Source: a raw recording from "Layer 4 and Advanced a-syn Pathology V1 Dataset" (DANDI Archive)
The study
Alpha-synuclein preformed fibrils, which seed Lewy-like aggregates, were injected into mouse primary visual cortex (V1). Neuronal calcium was then imaged in vivo to follow layer 4 activity 3-6 months after injection and, in other mice, activity at an advanced stage of pathology.

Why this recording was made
It is one of many runs, here from live Scnn1a-Cre:GCaMP8s mouse 1155, 3 months after injection; whether it received fibrils or was a control is not stated. The run is labelled DG, read as drifting gratings; stimulus times are not stored. Two-photon imaging shows GCaMP8s, mainly in layer 4 excitatory neurons; it brightens when they fire and does not label aggregates. Left: fluorescence, fixed contrast. Right: same field, dF/F above each pixel's 30th percentile in this clip, black 0% to white +76%; decreases are not shown, fine speckle is noise and embossed edges are tissue motion. The clip covers 0-59.6 s: 150 frames, 0.4 s apart, each averaging 4 raw frames (10 Hz), excerpted from a longer run. Frames were rigidly aligned, smoothed and downsized; bleaching is uncorrected. Scale is not recorded; orientation may be rotated or mirrored.

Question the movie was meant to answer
During a visual stimulation run, which cells in this field, if any, change in calcium signal, when, and do they change together or separately?

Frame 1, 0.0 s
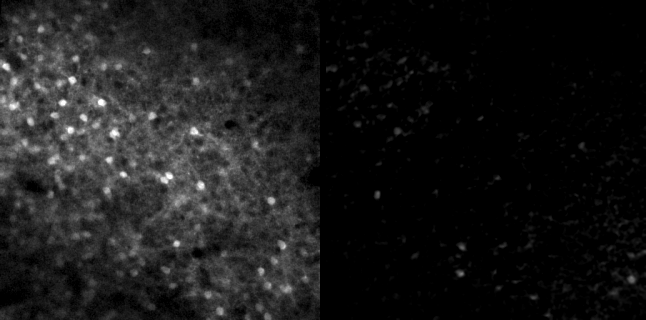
These are mainly layer 4 excitatory neurons of mouse visual cortex, the main recipients of visual thalamic input, which they pass on largely to layer 2/3. When such a neuron fires, calcium enters through voltage-gated channels and binds GCaMP8s, which brightens within tens of milliseconds and fades over hundreds as calcium is cleared. In healthy V1, a drifting grating typically drives only cells tuned to its orientation, direction and place in visual space, so responses are often sparse. In this dataset, alpha-synuclein fibrils may seed aggregates that disturb synapses and excitability, but this mouse's treatment is unknown and aggregates are invisible here.

Labelled somata sit in a haze of dendrites and axons across a broad diagonal band; the dim flanks probably reflect uneven expression or a tilted plane leaving the layer. Dark, unlabelled gaps are probably blood vessels. Several somata are bright at rest, which could mean more indicator, higher resting calcium or ongoing firing; brightness alone cannot tell.

The population is mostly quiet now. Only a few scattered, soma-sized spots rise modestly above baseline, without a shared surge, so a few cells may be weakly active or still decaying from earlier firing. One frame cannot link them to a grating.

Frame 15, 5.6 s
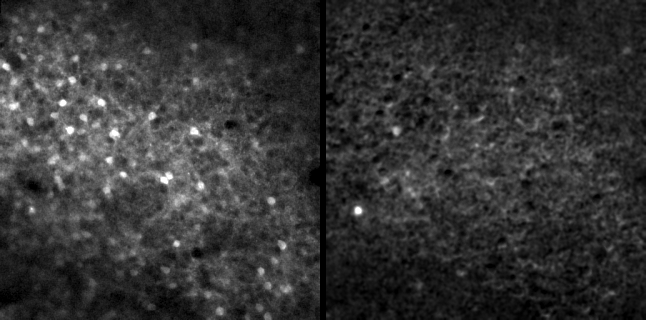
One neuron in the dim flank fires strongly, almost alone: its soma first rises at 4.0 s to about half above baseline, sags by 4.8 s and reaches the top of the dF/F range by 5.6 s. Such rises, confined to one cell body, fit bursts of spikes whose calcium adds up faster than it is cleared. A second soma, within the bright band, is only weakly raised at 0.0 s, fades, flickers up at 4.0 s and climbs to about half above baseline at 5.6 s, so it may be firing intermittently.

The haze of dendrites and axons also brightens broadly around 2.0-2.8 s, briefly at 4.0 s and again at 5.6 s. Many somata look dark within it mainly because they brighten less in proportion: at 5.6 s the whole field is about 20% above its quiet level and nearly every soma has brightened in raw fluorescence too. Shared synaptic drive, from a grating or arousal, explains that better than a focal shift, although tissue motion embosses the first episode. Without stimulus times, neither the burst nor the haze can be tied to a grating here.

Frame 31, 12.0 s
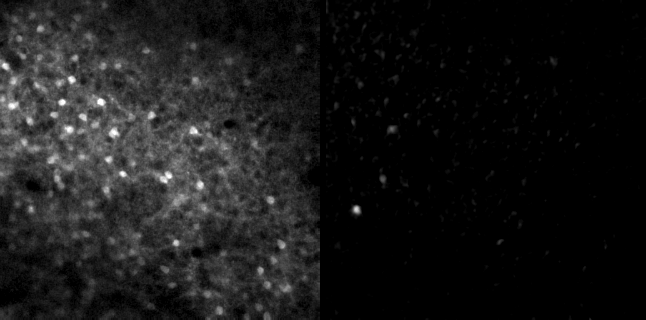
Three neurons fire on separate schedules rather than as one ensemble. The dim-flank neuron stays well above baseline in every frame from 5.6 to 12.0 s, only weakening at the end. Because GCaMP8s fades within about a second, this probably means repeated firing, not the slow tail of one burst. It also persists through the haze's rises and falls, so neither the shared haze nor a focal shift explains this cell.

The band soma active at 5.6 s is weak by 7.2-7.6 s, peaks at 8.8-9.2 s, then declines unevenly, supporting intermittent firing. A third, elongated source, perhaps two touching cells or a soma with its dendrite, is bright at 6.8 s, weak by 7.6 s and bright again at 10.8 s. These offsets suggest partly different inputs or tuning.

The haze peaks at 6.4, 8.8 and 10.4 s, then drops almost entirely below threshold at 12.0 s. At each peak the somata brighten too in raw fluorescence and keep their contrast against the neuropil, so shared synaptic drive probably dominates; embossing at 6.8-7.6 s shows a tissue shift as the first peak falls. Most somata show no distinct transient above this shared rise.

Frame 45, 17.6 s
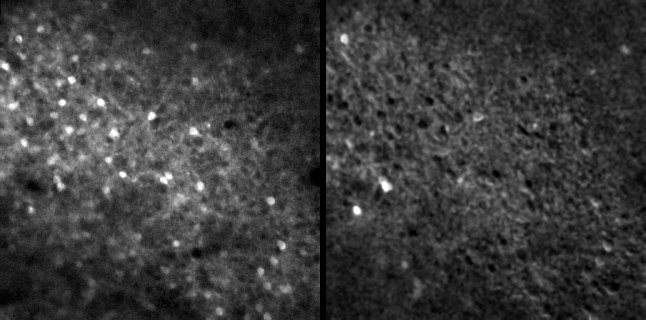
One band neuron fires a burst early in this interval, and two other sources become strongly active together at its end. The band soma jumps from near baseline at 12.4 s to about 70% at 13.2 s, then decays over roughly two seconds. The dim-flank neuron is strong at 13.2-14.4 s, falls to about 28% at 15.6 s, partly recovers from 16.0 s and is strong again at 17.6 s, so its firing probably comes in bouts. The elongated source stays weak until 16.8 s, then reaches the top of the range by 17.6 s, as a fresh burst would. A soma at the band's far edge also brightens sharply at 17.6 s; with one frame, its burst is less certain.

The haze swells at 14.0 s, collapses by 15.6 s and surges at 17.6 s. With peaks at 2.0, 6.4 and 10.4 s before it, it now recurs about every 4 s. Other grating runs in this dataset share a 4.0 s rhythm, whereas a spontaneous run from this mouse does not, so a repeating stimulus probably drives it. In layer 2/3 of mouse V1, gratings drive neuropil more reliably than nearby somata (PMC5519560). Movement embosses edges at 17.6 s, but nearly all somata keep their contrast, so it adds little to the surge.

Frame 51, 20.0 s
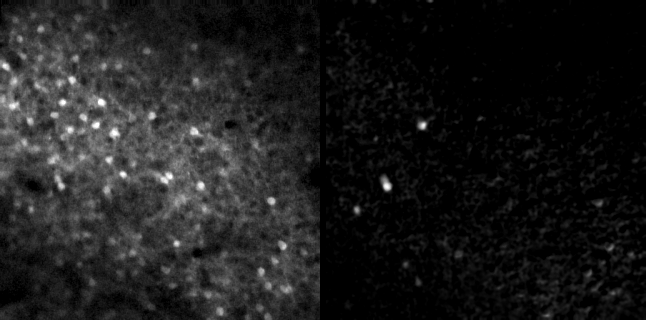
The elongated source and the dim-flank neuron keep firing together for about two seconds, while a band soma joins late. The dim-flank neuron stays strong to 19.2 s and weakens by 20.0 s, whereas the elongated source, although one end sags at 18.0 s, peaks around 18.4-18.8 s and is still near the top of the range at 20.0 s. The band soma emerges at 19.2 s, peaks around 19.6 s and remains bright at 20.0 s. All three outlast the haze, which is almost gone by 20.0 s, so their signals are probably real firing, overlapping but not synchronous.

The haze makes its largest surge so far at 18.4 s, about 40% above the quiet level across the field. The somata gain contrast rather than losing it, so this is probably a strong shared input to dendrites and axons, about 4 s after the 14.0 s rise. Two dim-flank sources flash with it, one with a surrounding patch that could be its dendrites, and fade over about a second, as brief bursts would. At 19.2-19.6 s roughly a tenth of somata lose contrast, so a small focal shift accompanies the decline.

The edge soma fades gradually from 17.6 s to near the haze level by 18.8 s, which fits a short bout.

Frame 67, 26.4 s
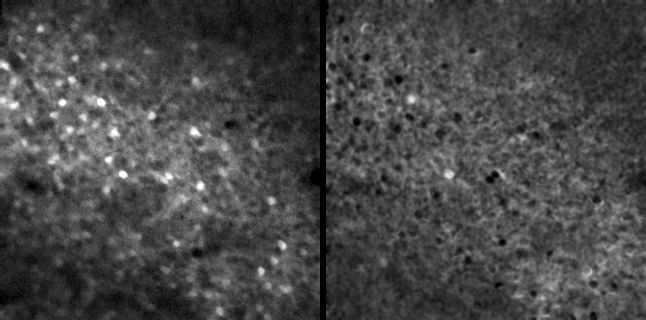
The active set turns over as earlier cells wind down and others take their place. The dim-flank neuron and late band soma fade over 20.0-22.0 s. The elongated source loses one end by 21.2 s while the other lingers, so its parts are not locked together, as expected of touching cells or a soma and dendrite. Another dim-flank source is raised at 21.2 s but largely gone by 21.6 s, fitting a brief burst. A soma at the band's far end then rises at 22.0 s, nears the top of the range at 23.2 s and falls by 24.4 s, probably one short bout, with a smaller rise at 26.0 s.

Two resting-bright band somata rise from 22.4 s, one to about half above baseline and one more modestly. Both stay raised; the second jumps to about 64% at 26.4 s, well above the haze around it, so it is probably starting a burst.

The haze rises weakly at 22.4-22.8 s, then strongly across nearly the whole field at 26.4 s, keeping its roughly 4 s spacing. Shared, possibly visual, input probably drives it, because most somata brighten in raw fluorescence as well. A few somata blur or lose contrast at 26.4 s, so a small focal shift accompanies the rise, and the patch newly bright only then is uncertain.

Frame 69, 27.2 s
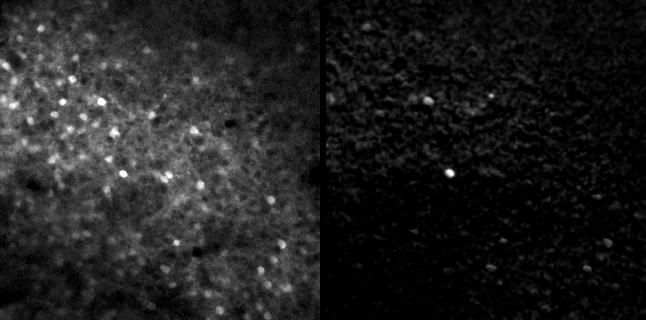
One resting-bright band soma, already strong at 26.4 s, reaches the top of the dF/F range by 26.8 s and stays there at 27.2 s. It does so while the haze collapses around it, so the shared rise cannot explain it. The neuron is probably firing in a fresh burst, with calcium entering faster than it is cleared.

A second resting-bright band soma, raised to about half above baseline since 26.0 s, holds that level as the haze falls. This may be weaker firing that overlaps with the first cell's, but two frames cannot show a shared input.

Most other somata dim in raw fluorescence together with the haze, as expected if a shared calcium signal in the neuropil is ending rather than tissue simply returning to focus. The patch bright at 26.4 s fades over the same 0.8 s to a faint remnant, so it could be a brief local burst or a structure momentarily in focus. The faint, edge-like marks at the band's far end are probably residual movement, and a tiny spot seen only at 27.2 s is too brief to interpret.

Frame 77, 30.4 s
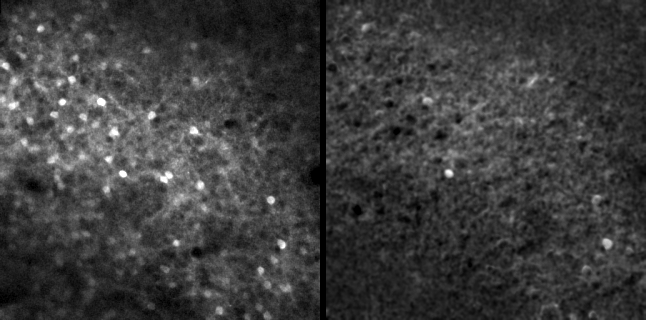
Three neurons fire in an offset sequence rather than together. The strongly active band soma winds down from 27.6 to 28.4 s, climbs again from 28.8 s to near its earlier strength at 29.6 s, dips at 30.0 s and is strong at 30.4 s, probably fresh bursts about three seconds after the last, although a tissue shift at 30.0 s may exaggerate the dip. A soma at the band's near end is active from 28.8 to 30.0 s and weakening by 30.4 s, probably one short bout. As it fades, a far-end soma, rising since 29.2 s, reaches about half above baseline by 30.0-30.4 s. The second resting-bright soma is moderately raised.

The haze returns at 28.8 s and peaks at 30.4 s, about 4 s after the last peak. The somata that look dark against it are brightening in raw fluorescence, only less in proportion, and almost none loses contrast, so shared drive is likelier than a focal shift despite the embossing at 30.0 s. A thin, dendrite-like process, clearest at 28.8 s, and a streak in the dim flank at 30.4 s may be neurites sharing that drive or brought slightly into focus.

The tiny spot noted at 27.2 s was not confined to that frame: it persists weakly to about 28.8 s, so it may be a small process.

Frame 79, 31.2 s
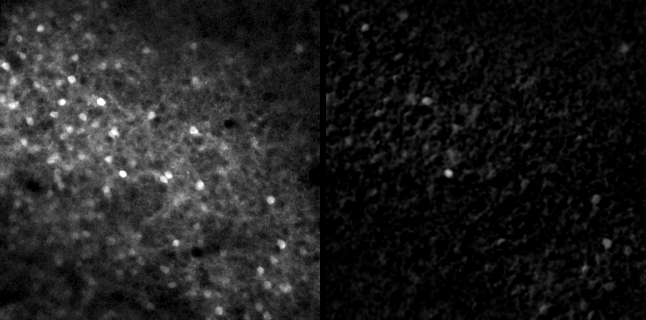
Two resting-bright band neurons keep a raised calcium signal as the haze around them collapses, so their signals probably reflect their own firing rather than the shared rise. The strongly active one stays high from 30.4 to 30.8 s and weakens to about 55% by 31.2 s, still far above its surroundings, which suggests that its latest burst is continuing or just ending. The second, moderately raised until now, brightens at 30.8 s and falls back by 31.2 s. This fits a brief extra burst, although dark edging beside it means tissue movement may exaggerate the peak.

The far-end soma declines steadily to a modest signal by 31.2 s, probably as firing slows and calcium is cleared, though part of its earlier height came from the shared rise around it.

The dim-flank streak disappears along with the haze, as expected of a neurite sharing that input, although a brief change of focus remains possible. A few faint somata, including one in the dim flank and one at the band's near end, stand out at 31.2 s, but too weakly to call firing.

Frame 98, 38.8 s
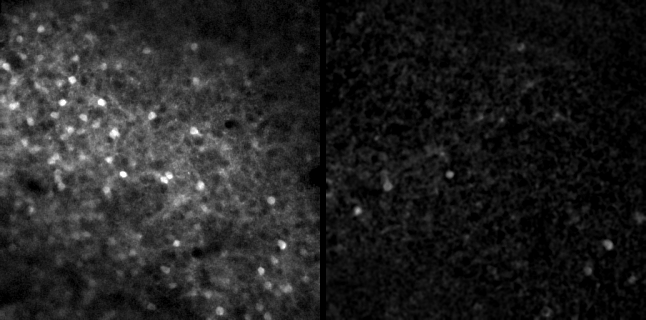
The strongly active band neuron probably keeps firing for most of this interval. Its soma is raised in every frame, peaks at 33.6 s and weakens by 38.8 s. GCaMP8s should fade much sooner without new spikes, although slowly raised resting calcium or a small focus drift could contribute. The second resting-bright soma stays modestly raised through 36.4 s and is nearly lost by 38.8 s.

Other neurons join at different times. The far-end soma rises at 34.0 s with the haze, then fires a stronger bout that starts at 36.8 s and peaks at 37.2 s, before any haze appears. One band soma and another far-end source are raised from 36.4 s, also in almost no haze, fitting short bouts. The dim-flank neuron that dominated the first 20 s, and had shown only a weak rise near 33.6 s since, jumps within one frame to near the top of the range at 37.6 s and remains raised at 38.8 s. It therefore follows the far-end soma rather than starting with it, favouring real but offset firing, though embossing at 37.6 s may inflate its peak. An elongated source at the band's edge is moderately raised.

The haze rises modestly at 34.0 and 37.6 s, still near the 4 s rhythm, with no loss of soma contrast.

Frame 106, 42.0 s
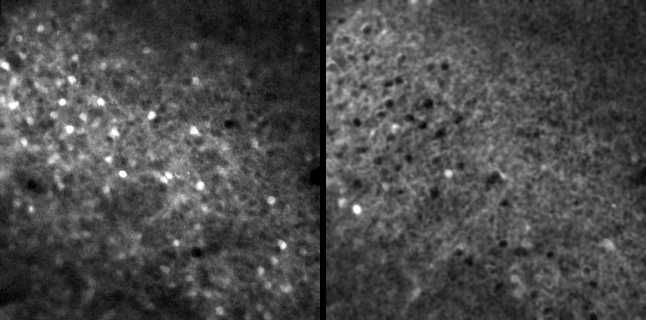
Two neurons fire again in overlapping bouts while most of the population shows no distinct transient of its own. The strongly active band neuron stays only modestly raised until 40.4 s, jumps to near the top of the dF/F range by 40.8 s, holds at 41.6 s and begins to drop by 42.0 s, probably a fresh burst ending. The dim-flank neuron sags at 39.2 s, climbs to near the top by 40.8 s and is strong again at 41.6-42.0 s. Because one falls as the other stays high, a common signal or focal shift cannot explain both; they probably receive partly different drive.

The elongated edge source fades by 40.0 s and flares at 40.8 and again at 41.6 s. The far-end soma fades by 40.0 s but recovers to about half above baseline by 42.0 s. Nearby band sources flash at 40.8 s too, amid rising haze. Another resting-bright band soma, near baseline at 41.6 s, is clearly raised at 42.0 s, probably starting a burst.

The haze peaks at 40.8 s, dips, and fills the field at 42.0 s, about 35% above its quiet level. Somata that look dark there are still brightening in raw fluorescence, with contrast kept, so a strong shared input is likelier than a focal shift. The dim-flank streak returns with it, fitting a neurite that shares this input.

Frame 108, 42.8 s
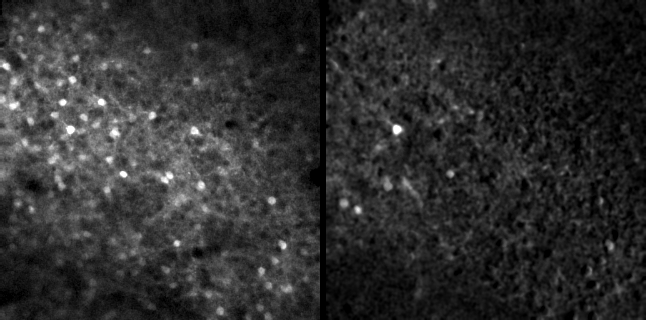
One resting-bright band neuron fires strongly as the dim-flank neuron begins to wind down, so activity passes between cells rather than rising across the population. The band soma, the one active around 5.6 and 8.8 s, is already well above its surroundings at 42.0 s, reaches the top of the dF/F range by 42.4 s and stays there at 42.8 s. Because the haze falls by about half over those same frames and most other somata dim with it, the shared signal explains this rise poorly; a burst of spikes is more likely. A short extension from the soma is also raised, probably calcium in a proximal dendrite.

The dim-flank neuron drops only slightly from its peak, as expected when firing starts to slow, while a smaller source beside it is clearly raised through 42.4 s and declines by 42.8 s. The long-active band soma, still raised at 42.0 s, also declines.

A thin process and a nearby soma emerge by 42.4 s and fade more slowly than the haze. They may be active, but two frames cannot exclude a small change of focal position.

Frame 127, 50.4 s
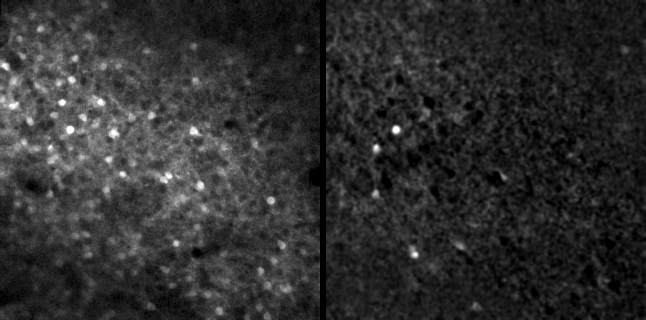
One resting-bright band neuron probably keeps firing for most of this interval, while activity around it turns over. Its soma drops to a modest signal at 44.0 s, when nearly the whole field falls below threshold, then sits at the top of the dF/F range in every frame from 44.8 to 50.4 s, where the display cannot show further changes. GCaMP8s should fade within about a second without new spikes, and the signal persists through both low and high haze, so neither shared input nor focus explains it. The short extension, probably a proximal dendrite, brightens with it until 46.4 s.

The thin process and its adjoining soma brighten again from 44.8 s in little haze, stay strong to 48.0 s and fade by 48.8 s, which favours real firing. The dim-flank neuron fires two more bouts, a short one at 44.8 s and a strong one at 46.8-48.0 s, then weakens. Another dim-flank soma brightens at 49.2 s and holds at 50.4 s.

The haze peaks at 46.8 s and stays high to 48.0 s. Most somata brighten with it in raw fluorescence, but up to a tenth lose contrast at 47.6-48.0 s, so shared drive probably dominates with some focal shift. Two band sources, rising from 49.6-50.0 s and clear at 50.4 s, are probably starting to fire.

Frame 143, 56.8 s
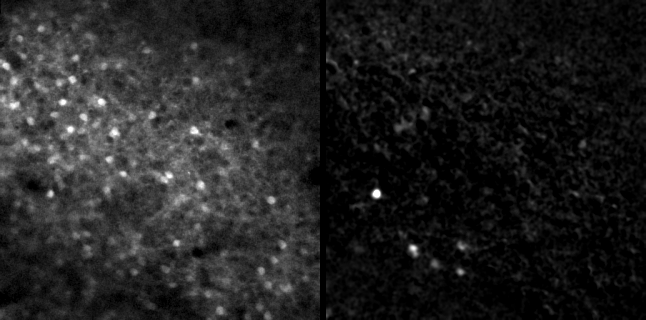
Activity passes from the long-firing band neuron to another cell at the band's edge, and a small dim-flank group joins later. The long-firing neuron declines to a weak signal at 52.4 s, recovers to over half above baseline at 54.4 s and falls again by 56.8 s, as expected when firing slows with a smaller bout in between. The edge soma, one of the two sources rising at 50.4 s, also fades by 52.4 s. It then climbs from 53.2 s, is at the top of the dF/F range from 53.6 s and, in raw fluorescence, peaks at 56.0 s at almost three times its resting level before falling by 56.8 s. The haze changes only modestly meanwhile, so repeated firing is the likeliest cause; a faint process above the soma may be its dendrite. The other source stays bright to 50.8 s, then weakens by 52.4 s.

In the dim flank, four neighbouring sources are raised together by 55.6 s, but not from one start: two rise from 53.6-54.0 s and the others jump at 55.2 s. They remain raised, some less so, at 56.8 s. Shared input is possible, but the staggered onsets argue against a single event. A band soma bright at 55.6 s has a dark edge, suggesting movement.

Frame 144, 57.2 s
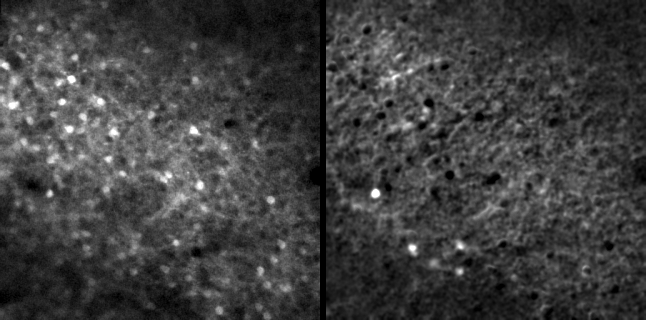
The edge soma and most of the small dim-flank group stay active while a field-wide signal rises around them. Within 0.4 s the haze jumps from almost nothing to nearly the whole field. Many band somata look dark against it, yet nearly all of them brighten in raw fluorescence, by a typical 14%, only less in proportion than the neuropil. A shared calcium rise in dendrites and axons, from a grating or arousal, therefore explains the jump better than a movement that carries cell bodies out of the plane. A few somata, about one in fourteen, do lose contrast, so a small focal shift probably accompanies it.

The edge soma stays at the top of the dF/F range, where the display is saturated, and holds steady against its brightening surroundings, supporting sustained calcium. Three of the four dim-flank sources remain clearly raised; the weakest rises only in step with the haze, so the group is not changing as a unit. Thin, dendrite-like processes in the band and a branched streak near its margin appear with the haze, and are probably neurites sharing the rise, perhaps helped into view by the small shift.

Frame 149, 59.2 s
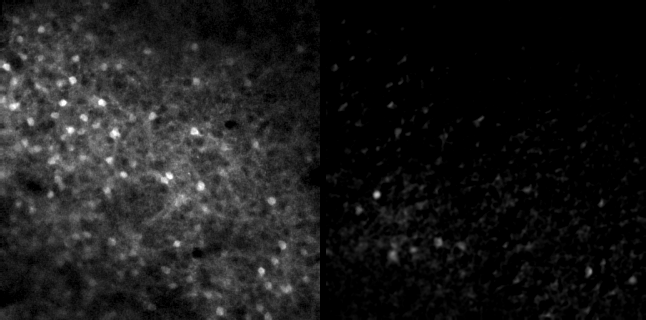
The edge soma is winding down through this interval. It looks pinned at the top of the dF/F range until 58.8 s only because the display saturates; in raw fluorescence its signal above the surroundings falls steadily, by about 40% from 57.2 to 59.2 s, as expected when firing slows and calcium is cleared. It had been strong for over five seconds, far longer than GCaMP8s should glow after one burst, so repeated spiking earlier remains the likeliest cause.

The dim-flank group does not fade as a unit: two sources are near the haze level by 58.0 s, whereas two stay moderately raised to 58.4-58.8 s. By 59.2 s all are faint.

A far-end soma shows only a bright rim at 58.0-58.4 s, fills in at 58.8 s and declines by 59.2 s. This may be a short bout, but the rim and embossing implicate movement. A band soma and adjoining process flash only at 58.4 s, equally uncertain.

The haze stays high to 58.4 s and collapses by 59.2 s as most somata dim with it. About one soma in nine loses contrast at 58.0 s and one in six at 58.4 s, the strongest focal shift of the clip, so movement adds to the shared signal here. Across the clip, the haze keeps a 4 s rhythm that suits a repeating stimulus, while single neurons fire in separate, sometimes overlapping bouts.

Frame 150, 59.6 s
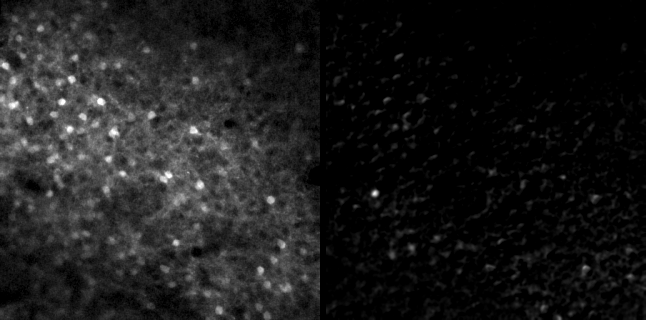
The edge soma remains the most active cell in view, but its calcium signal is no longer rising. Its dF/F appears to recover partly between 59.2 and 59.6 s, yet its raw fluorescence above the surroundings is essentially unchanged, about 2-3% lower. Fine embossing across the field shows that the tissue has shifted slightly, which is enough to produce so small an apparent gain. The cell is therefore probably still clearing calcium from its long bout, perhaps with some residual spiking, and a fresh burst is not supported. The haze stays low and no other soma rises comparably.

In the dim flank, two of the modestly raised sources decline as a neighbour holds roughly steady, so these cells are not changing as a unit. The weak far-end signals are no larger than the motion marks around them.

The clip ends with one still-raised neuron among a mostly quiet population. That is compatible with sparse V1 activity, but this cell cannot be tied to a particular grating or to alpha-synuclein.

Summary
These mainly layer 4 excitatory neurons receive visual thalamic input and pass activity largely to layer 2/3. When they spike, calcium enters and GCaMP8s brightens, then fades once firing slows. Two kinds of activity run through the minute. First, a haze of dendrites and axons brightens across the whole field about every 4 s, by up to about 40% of its quiet level, with its largest peaks near 6.4, 18.4, 26.4, 42.0, 46.8 and 57.2-58.4 s. Most somata brighten with it, only less in proportion, so they look dark against it. It is probably shared synaptic input; a focal shift adds clearly only at times, mainly 19.2-19.6, 26.4, 47.6-48.0 and 57.2-58.4 s. Second, a few neurons fire in separate, sometimes overlapping bouts. One dim-flank neuron was active from 4.0 to about 20 s, again at 37.6-42.8 s and at 46.8-48.0 s; an elongated source joined it at 17.6-20.0 s, and a band soma followed at 19.2-20.4 s. Another band neuron burst at 13.2 s, then fired repeatedly between about 26 and 43 s. A third was strong for most of 42.0-51 s. An edge soma climbed from 53.2 s, peaked at 56.0 s and declined to the end.

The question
Largely answered. Individual cells clearly change, mostly separately: the elongated source and late band soma at 20.0 s, one band neuron at 27.2 s, another at 44.8-50.4 s, and the edge soma at 53.6-58.8 s. Bouts overlap at 17.6-19.6 and 37.6-42.0 s; four dim-flank sources are raised together by 55.6 s, but from staggered starts. The neuropil changes together, at a 4.0 s rhythm. Four other grating runs, three from other mice, share that rhythm, whereas a spontaneous run from this mouse, recorded three months later, does not, so a repeating visual stimulus is its likely driver. The single-cell bouts do not follow the rhythm closely. Timing is known only to about 0.4 s, the dF/F display saturates at +76%, and small responses may be lost in noise. Without stimulus times, no bout can be assigned to a particular grating; without treatment status or an aggregate label, nothing can be linked to alpha-synuclein.

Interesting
The haze keeps a 4 s rhythm while its size varies severalfold between cycles. Grating direction, arousal or both could set that size. In layer 2/3 of mouse V1, gratings drive neuropil more reliably than nearby somata (PMC5519560). I am fairly confident of the rhythm, less of what scales it. Stimulus times, running and pupil records would separate these.

Some neurons stay strongly raised for many seconds, across more than one 4 s cycle, especially at 44.8-50.4 and 53.6-58.8 s. This could mean repeated spontaneous bursts, sustained drive or altered excitability. I am confident of prolonged signals, not of their cause. Stimulus-aligned trials, blank-screen runs, known controls and targeted electrophysiology would test it.

The dominant cell changes over time, as at 50.4-53.6 s. Different tuning or local competition could produce this, but chance timing could too. The turnover is clear, its mechanism a guess. Tuning curves, repeated trials and time-shuffled activity would separate these.

